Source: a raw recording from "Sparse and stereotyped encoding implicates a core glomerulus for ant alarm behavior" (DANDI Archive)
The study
The authors image odour-evoked calcium responses in the antennal lobe of living clonal raider ants (Ooceraea biroi), asking how alarm pheromones are represented across glomeruli and how alike this is between individuals.

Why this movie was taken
It is one of many recordings in which different ants receive alarm pheromones, general odorants or paraffin oil (negative control). Here a worker 91-98 days into adulthood (ie1-DsRed, ObirOrco-QF2, 15xQUAS-GCaMP6s) gets the alarm pheromone 6-methyl-5-hepten-2-one (12%) from 2.3 to 7.3 s. GCaMP6s in olfactory sensory neuron axons brightens as calcium rises. Right antennal lobe by two-photon; up is lateral, right is anterior, though the picture may be rotated or mirrored. Left panel: fluorescence, dim planes brightened up to 5-fold. Right panel: largest rise among planes over the first two volumes, black 0% or less to white +160%; falls are not shown. Both are projections of 8 of 33 planes (15 µm apart, depths 35-140 µm), so overlapping glomeruli can merge. 40 volumes, about 1.2 s apart, 0 to 47.18 s; 0.385 µm per pixel. Sideways shifts were cancelled; bleaching was not corrected. Movement or depth drift can cause speckle, patches or bright edges on the right.

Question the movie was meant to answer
Does calcium in the antennal lobe change with this odour, and if so where and when?

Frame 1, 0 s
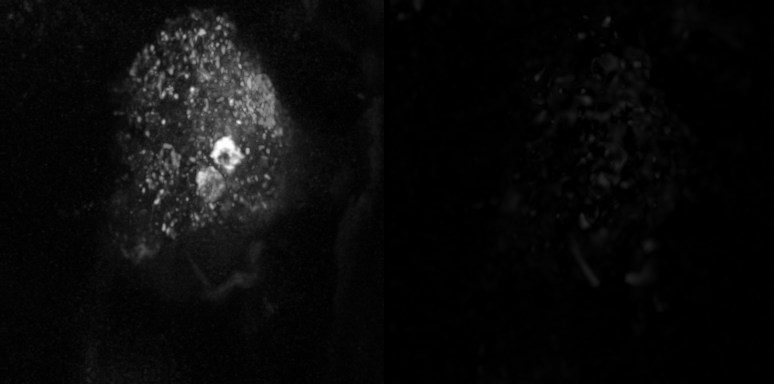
Olfactory sensory neurons in the ant's antenna send axons into the antennal lobe, where those expressing the same odorant receptor generally converge on one glomerulus, and local and projection neurons read them out. This species has roughly 500 glomeruli. Because ObirOrco-QF2 drives GCaMP6s only in Orco-expressing sensory neurons, the signal reports input to the lobe, not its output. When an odorant opens receptor–Orco channels, the neurons fire, calcium enters their terminals and GCaMP6s brightens. The experiment asks which axon populations 6-methyl-5-hepten-2-one, an alarm pheromone, recruits, and whether that input is broad or confined to a few glomeruli.

The lobe is now at rest, about 2 s before the odour. Resting GCaMP6s outlines an oval neuropil filled with fine puncta, probably axon varicosities or clumped indicator. Two neighbouring glomeruli stand out, one a bright ring around a dark core, as expected if sensory axons terminate mainly in a glomerulus's outer shell, as in honeybees. Their brightness could reflect dense axons, strong expression or high resting calcium, so it does not show that they are responding. The change map holds only faint, scattered flecks with no glomerulus-shaped rise, although this volume also helps define the baseline.

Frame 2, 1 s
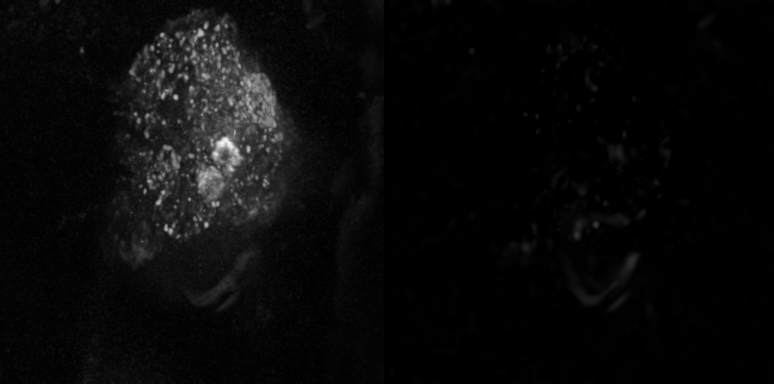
The sensory axons are still at rest, about a second before the odour arrives, and no glomerulus shows a clear calcium rise. The puncta keep their arrangement. The ring-shaped glomerulus is dimmer than in the first volume, and its rim and core have a slightly different outline. Its input may be spontaneously active, with calcium falling back, but a small depth shift that samples another level of its shell would look the same, and two volumes cannot separate these.

Some tissue really is moving: curved bands just medial to the lobe have changed shape and position, and the change map traces them as arcs. They lie outside the glomerular neuropil and are probably trachea, gut or sheath tissue shifted by the living ant's movements, so they are unlikely to be olfactory input. The few faint patches inside the lobe set the level a true odour response must exceed.

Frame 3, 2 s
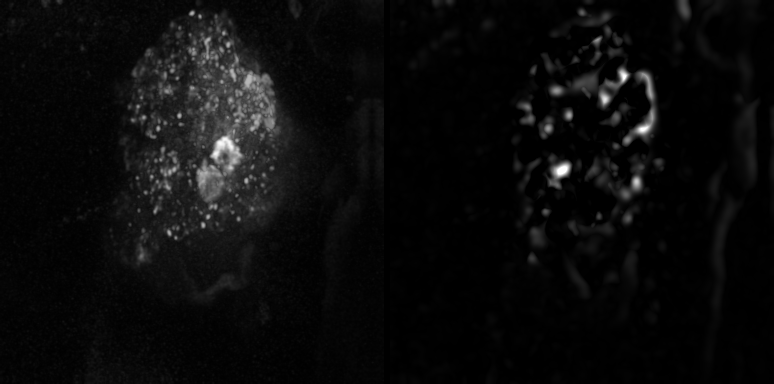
The brain has most likely shifted in depth just as the odour valve opens, so this volume shows no convincing odour response in the sensory axons. The change map suddenly fills with specks and rims, but few have the shape of a filled glomerulus. The strongest arc follows only the outer border of the glomerular cluster at the lobe's anterior-lateral edge, leaving its interior dark, as expected if the border moved into a plane. Many puncta have been replaced or dimmed, the medial bands have changed shape again, and tissue outside the lobe also registers rises, which olfactory input cannot explain.

The two bright glomeruli keep their places and do not clearly brighten. A compact spot in the posterior lobe is the best candidate for real calcium entry, but it could be a punctum moving into focus. The ant probably moved spontaneously, because odour has hardly had time to travel to the antenna; a startle at the valve or airflow cannot be excluded. A true response should persist and fill whole glomeruli.

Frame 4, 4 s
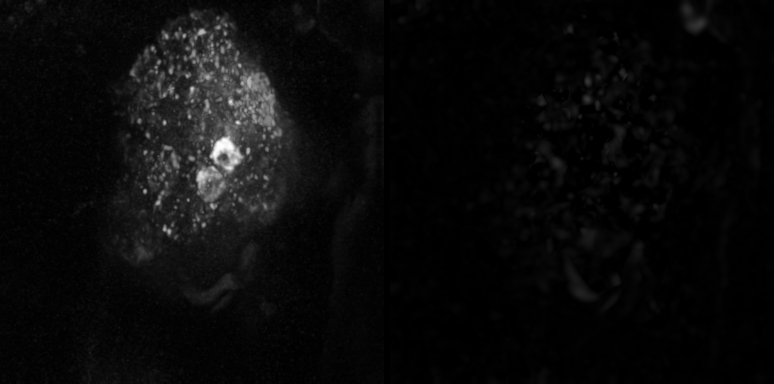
The brain has largely settled back to its resting depth, and more than a second after the odour command the sensory axons still show no clear calcium response. Nearly every rise from the last volume has gone, including the arc around the anterior-lateral cluster and the compact posterior spot, while the resting pattern of puncta has largely returned. GCaMP6s usually takes longer than one volume to decay, so such a complete, simultaneous loss fits tissue moving back better than calcium being cleared. The posterior spot is therefore no longer a good response candidate.

The ring-shaped glomerulus again has a crisp, bright rim, but the change map shows only a weak patch beside it, so it is near its baseline level rather than clearly activated. The strongest remaining traces include the medial bands outside the lobe, which are still moving. Odour may not yet have reached the antenna, or the recruited axons may be few, weakly driven or outside these planes.

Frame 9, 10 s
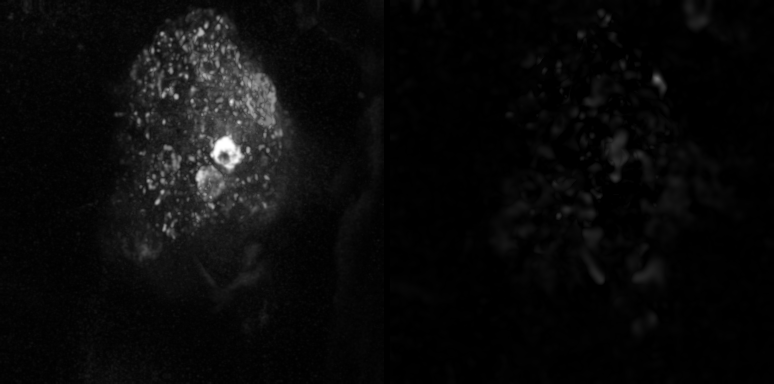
The sensory axons pass through the odour pulse without a convincing calcium response, but at 10 s, about 2 s after the command ended, the ring-shaped glomerulus brightens, with a fuller rim. It now exceeds every earlier volume, including the several since the pulse began, so the dim second volume in the baseline cannot by itself explain this. Its neighbour and the lobe as a whole do not brighten with it. The delay suits an odour response: in other recordings with this odour, including this ant's, a glomerulus in the same position begins to brighten at about 7–10 s, and related work from this laboratory measures peak responses roughly 7–12 s into a recording (PMC11265976). One volume cannot exclude a depth shift, since specks and a cluster-edge spot rise too.

An earlier candidate, a compact patch at the lobe's anterior-medial margin around 6 s, fades by 7 s and is lost by 8 s. It appears as the medial bands flare, so shifting tissue explains it at least as well as brief axon firing. Most puncta and the anterior-lateral cluster hold their resting pattern.

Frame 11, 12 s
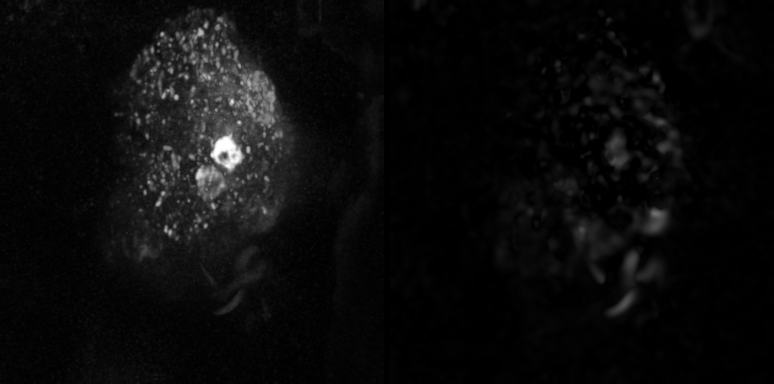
The ring-shaped glomerulus is probably receiving odour-driven input, a few seconds after the odour command ended. It stays raised at 11 s and by 12 s is about a fifth brighter than during the pulse, while its neighbour and the rest of the lobe do not brighten. At 12 s the lobe's puncta closely match their arrangement at 6 s, so similar tissue is being sampled and the ring's gain fits calcium entering its axons better than a new depth. The change map makes its rise shrink to a swirl at 11 s, but its fluorescence barely falls. A local displacement is less likely but not excluded.

Elsewhere, movement explains the changes. At 11 s the lobe was quieter; then a new curved band appears among the non-olfactory tissue medial to it, puncta in the posterior-medial lobe dim or change, and a patch rises at the anterior-medial margin. That margin also rose around 6 s, again as the medial bands flared, so the repeated pairing favours returning tissue over axon firing there.

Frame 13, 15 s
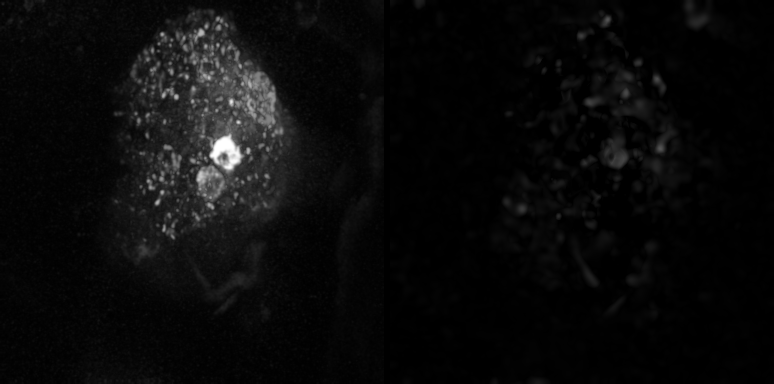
The ring-shaped glomerulus keeps its raised signal almost 8 s after the odour command ended, while the tissue disturbance at the medial edge subsides, so the two have separate causes. The ring is still about a fifth brighter than during the pulse, and the rise covers much of its medial-anterior shell at 13 and 15 s. Prolonged calcium in its sensory axons, probably driven by the odour, explains this better than the low baseline or the passing movement, though a lasting local displacement remains possible. In other recordings with this odour, a glomerulus in the same position also stays bright long after the pulse.

The rise at the anterior-medial margin shrinks by 13 s and is nearly gone at 15 s, together with the broad medial flare, while the curved bands are rearranged. This shared decline again favours movement over axon firing there. At 15 s, faint scattered patches spread laterally and anteriorly and some puncta change, so the lobe has probably not returned exactly to its resting depth.

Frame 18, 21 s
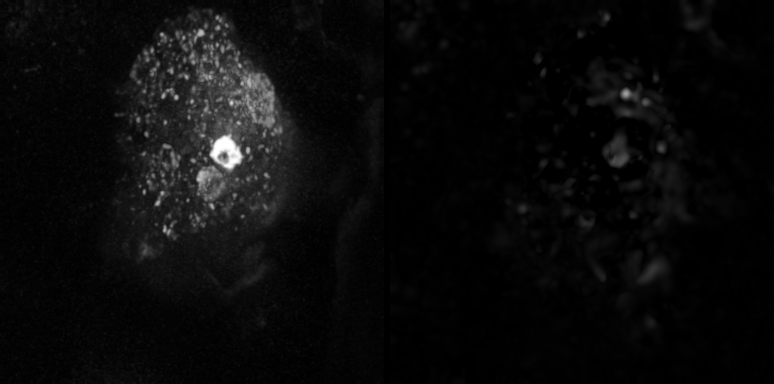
The ring-shaped glomerulus holds its rise through every volume to 21 s, at about a quarter above its level during the pulse, while no other glomerulus clearly joins it some 13 s after the odour command ended. Its neighbour has dimmed slightly over the same period. Such steadiness in one glomerulus, while surrounding tissue keeps changing, fits prolonged calcium in its sensory axons and so a sparse, probably odour-driven input. A local displacement could add to it: from 18 s a tongue extends laterally beyond the main patch and could be neighbouring neuropil.

The anterior-medial margin rises again at 18–19 s and largely fades by 21 s, once more with brightening of the medial bands, so movement still explains it best. By 21 s, a punctum and thin arcs strengthen beside the anterior-lateral cluster without filling it, which also looks more like displaced tissue than glomerular activation.

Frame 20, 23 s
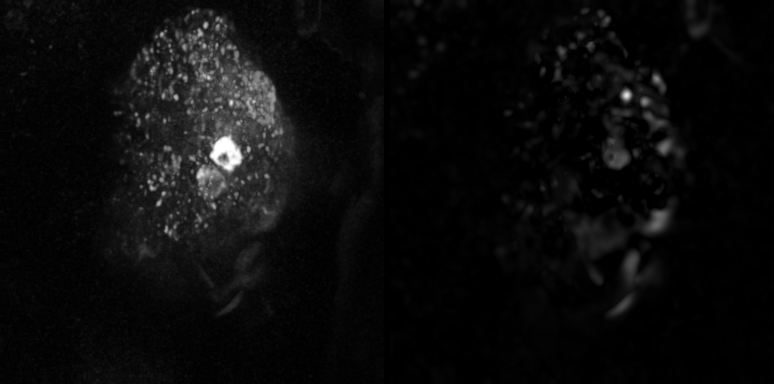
The lobe has probably shifted in depth again, about 16 s after the odour command ended, while the ring-shaped glomerulus remains the only one with a sustained rise. At 23 s rises appear together along the anterior edge, at the anterior-medial margin and in the non-olfactory bands medial to the lobe, which have also been rearranged. Flecks spread through the lateral lobe while many puncta change, a mixture that moving tissue explains better than axons of many glomeruli firing together.

The ring keeps its rise through this disturbance, now as a rounded patch with a dark spot, and its fluorescence barely changes, which supports slow calcium elevation in its axons. The lateral tongue strengthens at 22 s and mostly fades by 23 s, so it is probably separate neuropil or passing displacement rather than part of this glomerulus's input. The punctum beside the anterior-lateral cluster also persists, yet is too small to represent a filled glomerulus.

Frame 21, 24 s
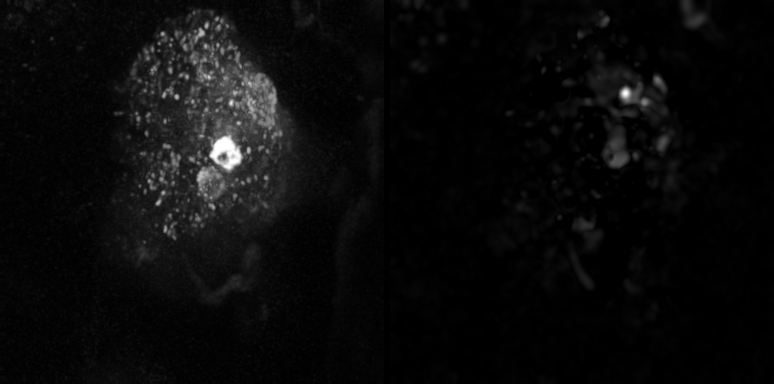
The lobe has partly settled after the disturbance at 23 s, and the ring-shaped glomerulus still carries the only sustained glomerular rise, about 17 s after the odour ended. The rise at the anterior-medial margin disappears within one volume, while the non-olfactory bands medial to the lobe rearrange into a V and lose most of their signal. So complete a loss, so well matched to the bands, again fits tissue sliding out of the sampled planes better than GCaMP6s decaying after axon firing.

The ring stays about a quarter brighter than during the pulse, still notched by a dark spot, as expected if calcium in its axons remains high. The tongue on its lateral side strengthens again. The tongue is therefore not a single passing displacement; it is probably neighbouring neuropil that comes and goes with small depth shifts, though fluctuating input is possible. The punctum beside the anterior-lateral cluster also persists, now with faint haze around it, but no whole glomerulus fills there.

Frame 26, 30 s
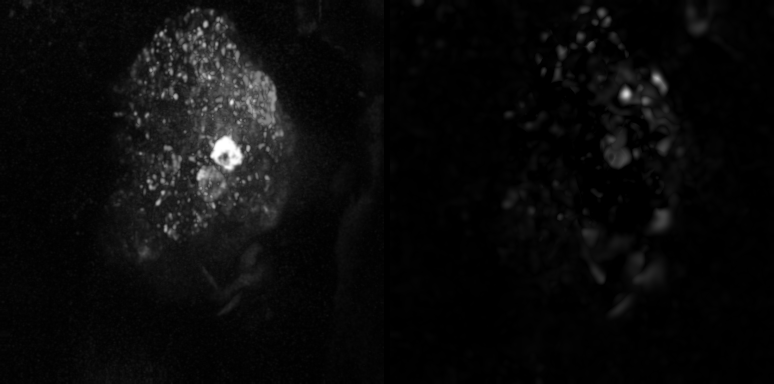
The lobe is probably moving back and forth between a few depths, while the ring-shaped glomerulus keeps its probable odour-driven rise about 23 s after the pulse ended and no other glomerulus clearly joins it. The change map at 28 s largely returns to its pattern at 24 s, whereas 25, 27 and 29 s share scattered puncta and a spot on the ring's anterior flank. Such rapid switching of many small structures fits repeated displacement, perhaps from gut or muscle movement, better than repeated axon firing.

The tongue lateral to the ring is clearest at 24 and 28 s, when that flanking spot is weak, supporting neighbouring neuropil entering and leaving the sampled planes. The ring's own fluorescence changes by only a few percent across these shifts, so they do not explain its rise, and slowly elevated calcium remains the better reading. The anterior-medial margin rises again at 30 s as the medial bands rearrange, repeating the movement-linked pattern. The punctum and arc beside the anterior-lateral cluster persist without filling it.

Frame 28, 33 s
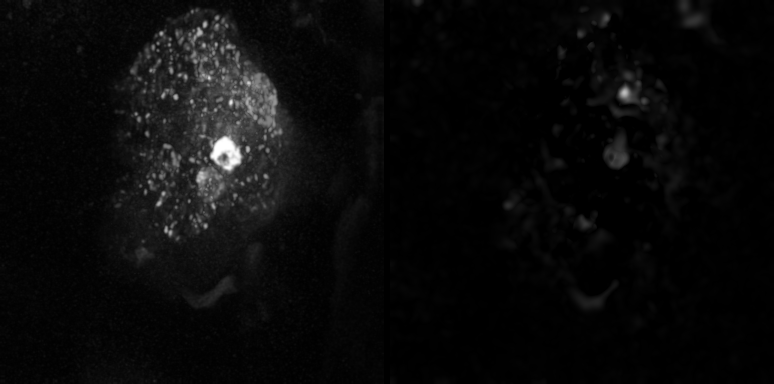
The lobe has probably returned to the depth it occupied at 24 and 28 s, and about 25 s after the odour pulse ended the ring-shaped glomerulus still holds its rise. At 31 s, scattered puncta, the spot on the ring's anterior flank and the arc along the outer edge of the anterior-lateral cluster are all raised. By 33 s most have faded together, and the tongue lateral to the ring stands out cleanly again. This switch within one volume, with the non-olfactory medial bands re-forming as a crescent, supports displacement over GCaMP6s decay.

The anterior-medial margin is already quiet at 31 s while parts of the medial bands remain raised, so their pairing is looser than earlier notes suggested, though the bands were changing shape. The ring's rise survives both states almost unchanged, as lasting calcium in its axons would. The punctum beside the cluster also survives, but it built up only gradually from about 13 to 22 s and fills no glomerulus, so slow drift may explain it.

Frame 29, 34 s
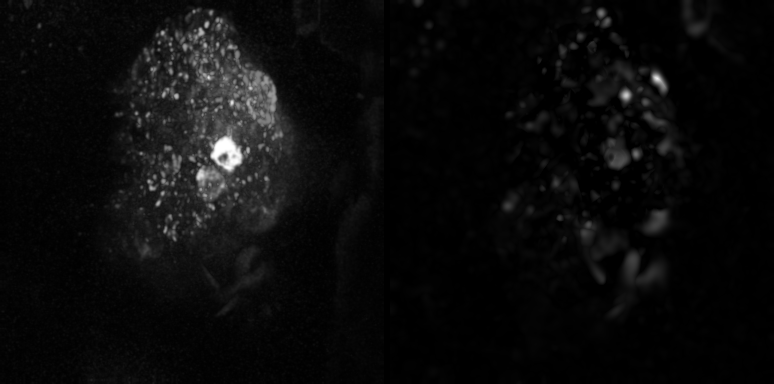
The lobe has probably swung back to its other depth, about 27 s after the odour pulse ended, rather than recruiting new glomeruli. Within one volume, the arc on the outer edge of the anterior-lateral cluster, the spot on the ring-shaped glomerulus's anterior flank and many puncta rise again, much as at 31 s. The tongue lateral to the ring fades at the same time. The non-olfactory medial crescent breaks into separate strands, and tissue beyond the lobe's anterior-lateral side also changes outline, neither of which sensory axon firing would explain.

The anterior-medial margin, quiet at 31 s, rises again beside these strands, so it probably depends on how the medial tissue is deformed as well as on lobe depth. The second resting-bright glomerulus, just medial to the ring, looks fuller but remains about a tenth dimmer than during the pulse, so it is not activated. The ring beside it stays almost a quarter brighter, a contrast that favours input specific to the ring's sensory neurons.

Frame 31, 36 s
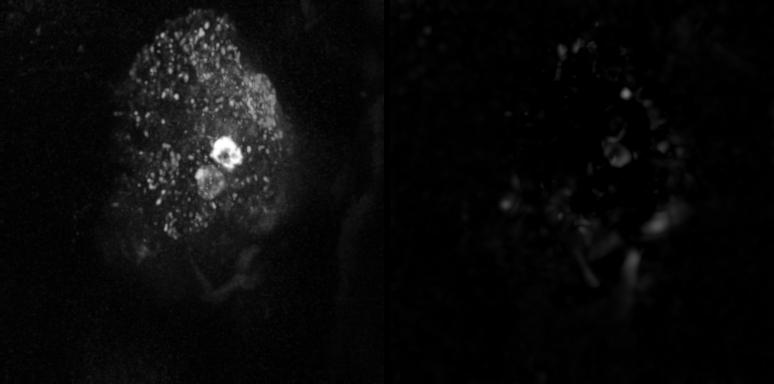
The lobe has probably moved through an intermediate depth and settled, and about 29 s after the odour command ended the ring-shaped glomerulus's rise is weakening slightly. By 35 s the arc outside the anterior-lateral cluster has weakened; by 36 s it is gone, along with the spot on the ring's anterior flank and most raised puncta, while the medial bands re-form a V. At the anterior-medial margin the compact rise dissolves into a diffuse band at 35 s and gathers again at 36 s, a rearrangement that tissue displacement explains better than fluctuating calcium.

At 35 s the tongue lateral to the ring broadens while the flanking spot is still present, so the two do not simply alternate and the lobe takes more than two depths. The ring's rise shrinks to a thinner-edged patch by 36 s, but the glomerulus is still nearly a fifth brighter than during the pulse; displacement, slowly falling calcium and bleaching could all contribute to the loss. The punctum beside the cluster survives without any glomerulus filling around it.

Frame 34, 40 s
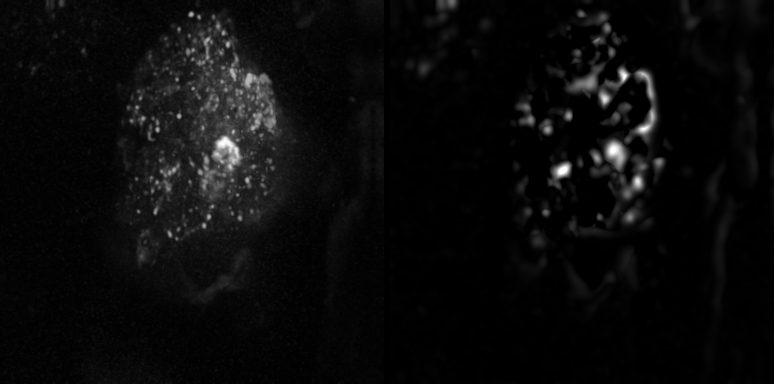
The whole brain has almost certainly jumped in depth, about 33 s after the odour command ended, and its sensory axons have not been freshly recruited. The lobe is quiet at 38 s and only faintly speckled at 39 s, with the ring-shaped glomerulus still raised. Then, within one volume, strong rises appear across the lobe, while many puncta are replaced and tissue beyond its anterior and lateral-posterior sides also registers rises.

The ring gives clear evidence: its change signal jumps, yet its overall fluorescence falls by almost a third and its neighbour fades. Tissue leaving one plane for another would do this; new calcium entry should brighten the glomerulus. The anterior-lateral cluster again gains a bright border around a largely dark interior, a compact posterior spot appears, and the puncta closely resemble those at 2 s. This recurrence without odour strengthens the movement explanation for that earlier volume.

At 39 s the medial bands flare while the anterior-medial margin stays quiet, again loosening their pairing.

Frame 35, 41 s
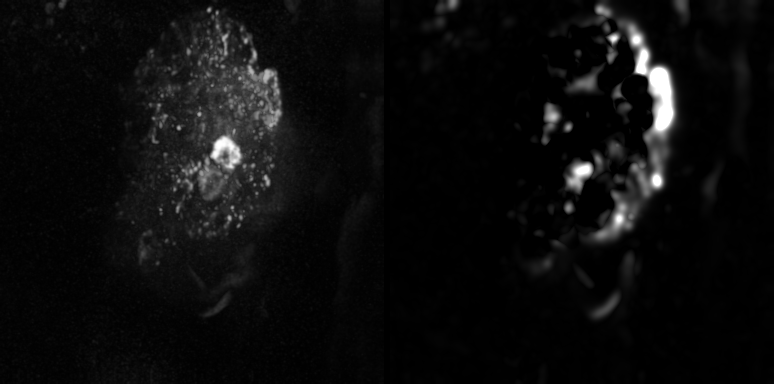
The ant has probably moved abruptly, stretching or tilting its brain, about 34 s after the odour command ended; no new glomeruli are being recruited. The anterior-lateral cluster moves anteriorly by a small fraction of the lobe's width, while the ring-shaped glomerulus stays put. Aligning each volume therefore cannot cancel the motion everywhere, and labelled tissue enters space that was dark at baseline. This explains why the strongest rise forms a nearly continuous rim along the lobe's anterior side, crossing glomerular boundaries and leaving the cluster's former area dark. The non-olfactory medial bands also re-form as a crescent. Sideways deformation is therefore involved as well as depth.

The ring partly regains its bright rim and dark core, and its neighbour reappears, but the ring is still dimmer than at 39 s and its change signal breaks into patches. With the tissue this distorted, the volume says little about calcium in its axons.

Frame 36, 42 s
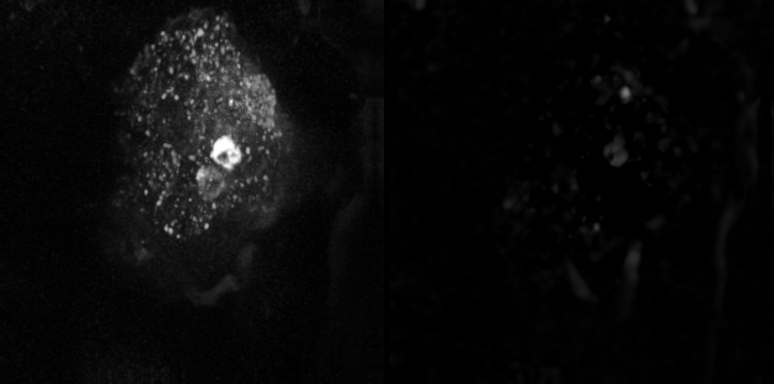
The brain has almost completely sprung back, about 35 s after the odour command ended, and the ring-shaped glomerulus emerges with its long rise intact. Within one volume, the anterior-lateral cluster returns toward its resting place, puncta refill the lobe, and the bright anterior rim vanishes. So large and simultaneous a loss, together with the cluster's return, shows that the rim was displaced tissue rather than GCaMP6s signal decaying. The non-olfactory medial bands again form a faint V.

The ring brightens to about a sixth above its level during the pulse, with the small lateral tongue, although its neighbour and the lobe as a whole are dimmer than then. Its gain therefore returns with the familiar anatomy, which fits slowly declining calcium in its axons after an odour response better than the jump itself; the low baseline cannot account for it. The punctum beside the cluster also reappears, with faint haze but no filled glomerulus.

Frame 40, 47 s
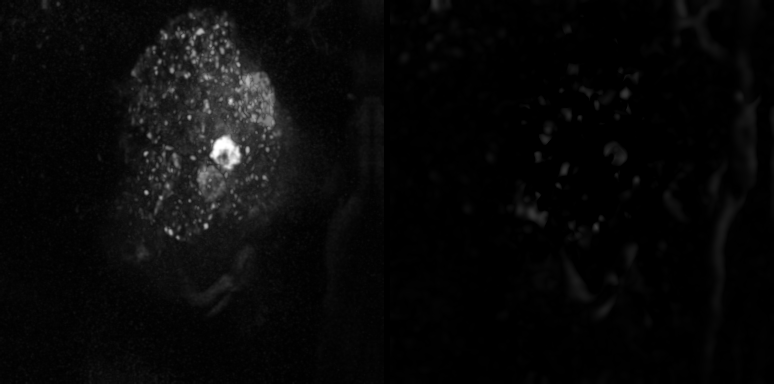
The recording ends about 40 s after the odour command stopped, with the lobe having probably shifted once more and the ring-shaped glomerulus's rise much reduced. At 45 s the anterior-medial margin and the edge of the anterior-lateral cluster rise; by 46 s both rises are gone, and different puncta and a posterior-medial patch rise instead, largely persisting at 47 s. A branched structure beyond the lobe's anterior-lateral side rises too, probably trachea, which olfactory firing would not explain.

The ring's rise weakens sharply at 46 s and partly recovers to a crescent. The rest of the lobe dims at the same time, so displacement causes much of this loss, perhaps with bleaching and falling calcium. Even so, the ring is still about a tenth brighter than during the pulse, while the rest of the lobe is nearly a fifth dimmer. The punctum beside the cluster fades and partly returns, so it too depends on displacement.

The ring is therefore the likeliest odour-driven glomerulus: it alone brightened a few seconds after the pulse and stayed bright. Movement leaves this probable rather than proven, and weak input elsewhere or outside these eight planes could be missed.

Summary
Olfactory sensory neurons carry odour information from the ant's antenna into the antennal lobe, where axons sharing a receptor generally converge on one glomerulus. GCaMP6s in Orco-expressing axons reports their calcium, and so the input to the lobe. At 0 s the resting lobe shows dense puncta, two bright glomeruli, one ring-shaped, and an anterior-lateral cluster. As the odour command began, the 2 s volume filled with specks and border arcs that had mostly gone by 4 s, fitting brain displacement better than axon firing. No glomerulus was convincingly recruited through the pulse. The ring-shaped glomerulus then brightened from about 10 s, stood about a fifth above its level during the pulse by 12 s and a quarter by 17–31 s, and declined slowly, while its neighbour and the rest of the lobe dimmed. Displacements recurred, notably at 23 s and 25–36 s, and most strongly at 40–41 s, when the anterior-lateral cluster moved and then sprang back by 42 s. Medial non-olfactory bands kept rearranging. At 47 s the ring kept only a crescent-shaped rise.

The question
The movie answers: probably yes, in one glomerulus. Calcium appears to rise in the ring-shaped glomerulus from about 10 s, some 7 s after the odour command began, and to outlast the pulse by more than 30 s. The rise cannot come from the low baseline alone, since the ring exceeds every volume taken before and during the pulse. It is present when the puncta return to an earlier arrangement, and the neighbour does not share it. The same glomerulus brightens after this odour in two other recordings of this ant, and one in a matching position brightens from about 7–9 s in two other ants, so the delay suits a response. Alarm pheromones are sparsely represented in this species (PMC11265976), which one glomerulus would fit. The widespread 2 s signal, the anterior-medial patch at 6 s and the rim at 41 s are better explained by movement. Local displacement could still contribute to the ring's rise, I saw no paraffin oil trial from this ant, and weak, masked or unsampled responses remain possible.

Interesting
First, the ring-shaped glomerulus keeps a bright rim and dark core, suggesting that sensory terminals occupy mainly its shell, leaving the core to other neurons. I am moderately confident in the shell, not in what fills the core. Labelling projection neurons and synapses would test it.

Second, this glomerulus is bright before the odour and gains only about a quarter (the display clips its brightest parts, so this is a minimum), whereas the matching glomerulus in two other ants is not conspicuous at rest and roughly doubles. Calcium left from earlier odour trials might already be high here, leaving little room to rise, or its neurons might simply express more indicator; confidence is low in either. It could be the broadly alarm-responsive glomerulus described in this species (PMC11265976), but nothing here identifies it. Recording with a calcium-insensitive reference fluorophore, before any odour and after long rests, with paraffin oil trials interleaved, would separate these ideas.

Third, the medial bands repeatedly switch between V, crescent and strands, often while the lobe shifts. Gut, tracheal or muscle movement may push on the brain; moderate confidence in a mechanical link, low in its source. The 2 s shift is unlikely to be a flinch to the odour: it comes too early, and a similar jump occurs at 40 s without odour. Filming the body during repeated odour and paraffin-oil trials, with anatomical labels for these tissues, would test this.

